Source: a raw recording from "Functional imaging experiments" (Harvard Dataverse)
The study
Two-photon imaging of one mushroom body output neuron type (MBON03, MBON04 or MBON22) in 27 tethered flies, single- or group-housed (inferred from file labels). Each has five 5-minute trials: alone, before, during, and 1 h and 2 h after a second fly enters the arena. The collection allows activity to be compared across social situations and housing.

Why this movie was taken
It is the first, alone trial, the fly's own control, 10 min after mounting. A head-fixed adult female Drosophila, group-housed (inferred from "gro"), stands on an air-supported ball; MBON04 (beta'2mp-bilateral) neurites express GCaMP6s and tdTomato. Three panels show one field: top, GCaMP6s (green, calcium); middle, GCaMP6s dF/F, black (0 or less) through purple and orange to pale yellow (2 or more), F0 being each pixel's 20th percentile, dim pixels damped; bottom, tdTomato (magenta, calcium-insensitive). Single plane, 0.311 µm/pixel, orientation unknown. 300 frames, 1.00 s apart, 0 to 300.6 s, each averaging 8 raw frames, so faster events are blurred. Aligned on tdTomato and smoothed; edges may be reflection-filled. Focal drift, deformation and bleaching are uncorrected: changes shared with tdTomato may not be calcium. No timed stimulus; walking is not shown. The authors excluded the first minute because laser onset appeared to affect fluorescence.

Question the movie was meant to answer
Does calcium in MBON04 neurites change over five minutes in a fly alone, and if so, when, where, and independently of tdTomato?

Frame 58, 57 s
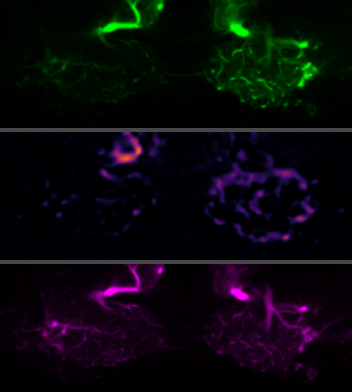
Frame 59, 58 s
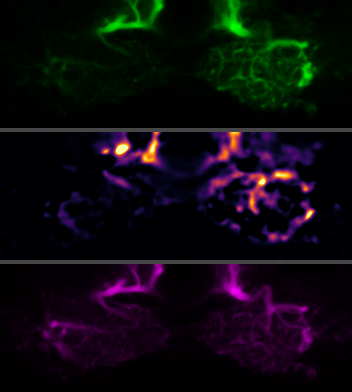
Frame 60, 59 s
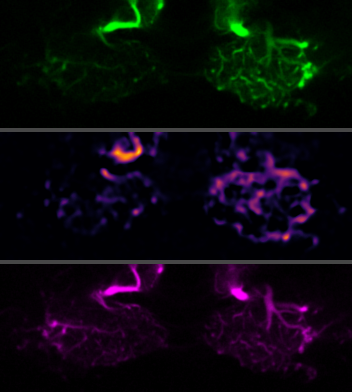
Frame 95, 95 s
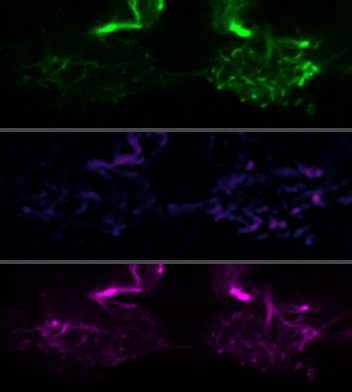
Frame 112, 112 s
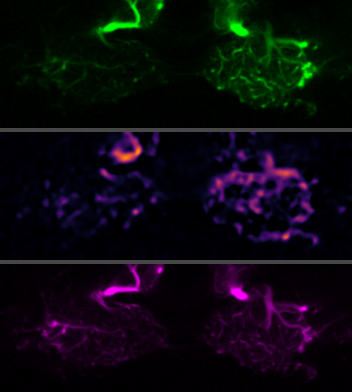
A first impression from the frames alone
Several brain displacements come just before a shared calcium rise. Seen: the jolt at 58 s precedes raised GCaMP6s at 59 to 67 s, the jolt at 171 s precedes the climb at 174 to 175 s, a small shift at 195 s coincides with onset of the rise peaking at 196 to 197 s, and the shift at 244 s precedes the step at 246 s. The jolts at 151 and 156 s are not followed by a clear rise, so the link is partial. Inference: a body movement, or the arousal that causes it, may recruit MBON04 within about 1 to 4 s; which movement type does so may matter. Few events, so chance is possible.

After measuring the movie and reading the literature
Lasting brain shifts go with MBON04 calcium
In five recordings of one fly, calcium in an output neuron of the learning centre rose on both sides after 27 of 39 lasting one-way shifts of the brain image but after only 7 of 39 jolts that sprang back, so calcium and brain position vary together, while what drives them remains untested.

The test that the first reader named comes out against the general claim. After correction for imaging depth, displacements in five recordings of this fly are followed by no gain in MBON04 calcium. The test is weak: injected 3 percent transients were missed and 6 percent ones recovered reliably only on the right. Behaviour, other flies and a calcium-insensitive green control could not be examined.

The observation itself is partly right. Six displacements stand 5 to 18 times above the median, and four of six are followed by a bilateral rise, or three of five if the event in the discarded first minute is left out. At 195 and 244 green steps up far more than red.

What follows the jolt matters. I sorted 106 displacements by whether the tdTomato pattern shifted lastingly. With lasting shifts that brighten the tracts, both meshworks rose in 27 of 39 cases and fell in 10, after subtracting the instantaneous optical effect. With opposite shifts both fell in 15 of 28, and one recording reversed. After jolts that sprang back, both rose in 7 of 39 and fell in 25. This matches the failures at 151 and 156, though 215 was a lasting shift with no rise.

Imaging could have produced part of this. A lasting shift changes which neurites are sampled in a single plane, and much of the ratio step is instantaneous. Pure optics does not readily explain further growth over 2 to 6 s, mostly in green, in 5 of 5 recordings, nor a bilateral green transient at 172 to 174 s in the 1 h recording with little red change. The direction labels are loose: the shift pattern in two recordings does not match the main one.

Movement as trigger is not shown. Equal shifts without a jolt gave the same rise on the right, though a smaller one on the left, and calcium predicts brain position better than the reverse. Joint drift back from a low state remains possible. My preferred reading, about 45 percent, is that a sustained posture or arousal state sets both brain position and calcium; this cause is inferred.

The nearest paper that I opened, PMC10168698, shows fly brain calcium, including mushroom body compartments, following walking. What is left as new is small: covariation of MBON04 calcium with lasting image shifts in one fly. The record does not describe it, and no source paper was found. The archive's treadmill traces and the other flies would be the deciding test.

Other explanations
1. Optics: depth change alters G/R because structures differ. For: depth regressors explain 25-55% of meshwork G/R variance; a large part of the step is at lag 0-1 s; pooled effect vanishes after depth correction; red has a small delayed gain and T ratio follows at about one sixth amplitude. Against: delayed growth mainly in green and not at lags -6 to -2; the near-stationary transient at 172-174 in 'after-1h'. As main cause about 30%; as a contributor, likely.
2. Displacement or movement recruits MBON04 within 1-4 s. For: asymmetric lags; in L, jolts with up shifts gain more than matched shifts without jolts (+0.071). Against: no such excess in R (-0.010); jolts that spring back are followed by lower, not higher, signal; calcium predicts depth better than the reverse. About 15%.
3. Chance or shared mean reversion: events sorted by lasting up shift start from low PC1 and low G/R, and both drift back. For: matched R shows no jolt effect. Against: shuffled-time p<0.001 and 5/5 movies, but those shuffles do not remove joint mean reversion. About 10%.

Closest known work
Nearest opened: PMC10168698 (passages read). Brain-wide calcium in Drosophila tracks walking; activity in most regions starts at or after onset, some mushroom body compartments show trials with an increase before; it cites mushroom body dopamine neurons correlated with walking. Same: movement-linked calcium in the mushroom body. Differs: walking measured; MBON04 not seen in the passages read; brain displacement not used as the event. Left as new: only that MBON04 meshwork calcium covaries with lasting image shifts in one fly.
PMC7606933 (passages read): bumblebee mushroom body extrinsic neurons reflect behavioural state. Same: state in output-type neurons. Differs: species, spikes, free walking.
PMC8354444 (passages read): modelling paper stating that dopamine neuron fluctuations correlate with movement and quiescence. Differs: dopamine neurons, model.
PMC4416108 (not opened, search result opening only): M4/6 neurons including MBON-beta'2mp in odour memory.
Two ids recalled for related dopamine work were not in the open collection.

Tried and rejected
Could processing have produced it? The movies are 8-frame averages, rigidly aligned, smoothed, 8-bit with gamma and fixed contrast. Duplicates: none. Saturated pixels removed from regions. One-second averaging can spread a step over lags 0-1, not 2-6. Rigid alignment leaves depth and deformation, so it can produce the lag 0-1 part. Single-plane imaging means a lasting shift changes which neurites are sampled; this could produce some of the association.
Measurements against my reading: pooled depth-corrected gain null; calcium onsets preceded by movement within 4 s 30/40 vs 20.8 expected raw (p=0.001) but 30/52 vs 26.6 (p=0.17) and 26/48 vs 24.2 (p=0.34) corrected; injected transients poorly recovered in L, so the null is weak; matched no-jolt comparison negative in R; down shifts reversed in 'after-1h'; PC1 maps not shared by 'before' and 'during'; calcium predicts depth better than depth predicts calcium.
For: a second depth proxy (tract minus mesh red) gave a delayed green gain in 5/5 movies, R 0.029, L 0.049; T also 0.010 (p=0.02).
Dropped: 'jolts trigger calcium' and 'same direction in all movies'.

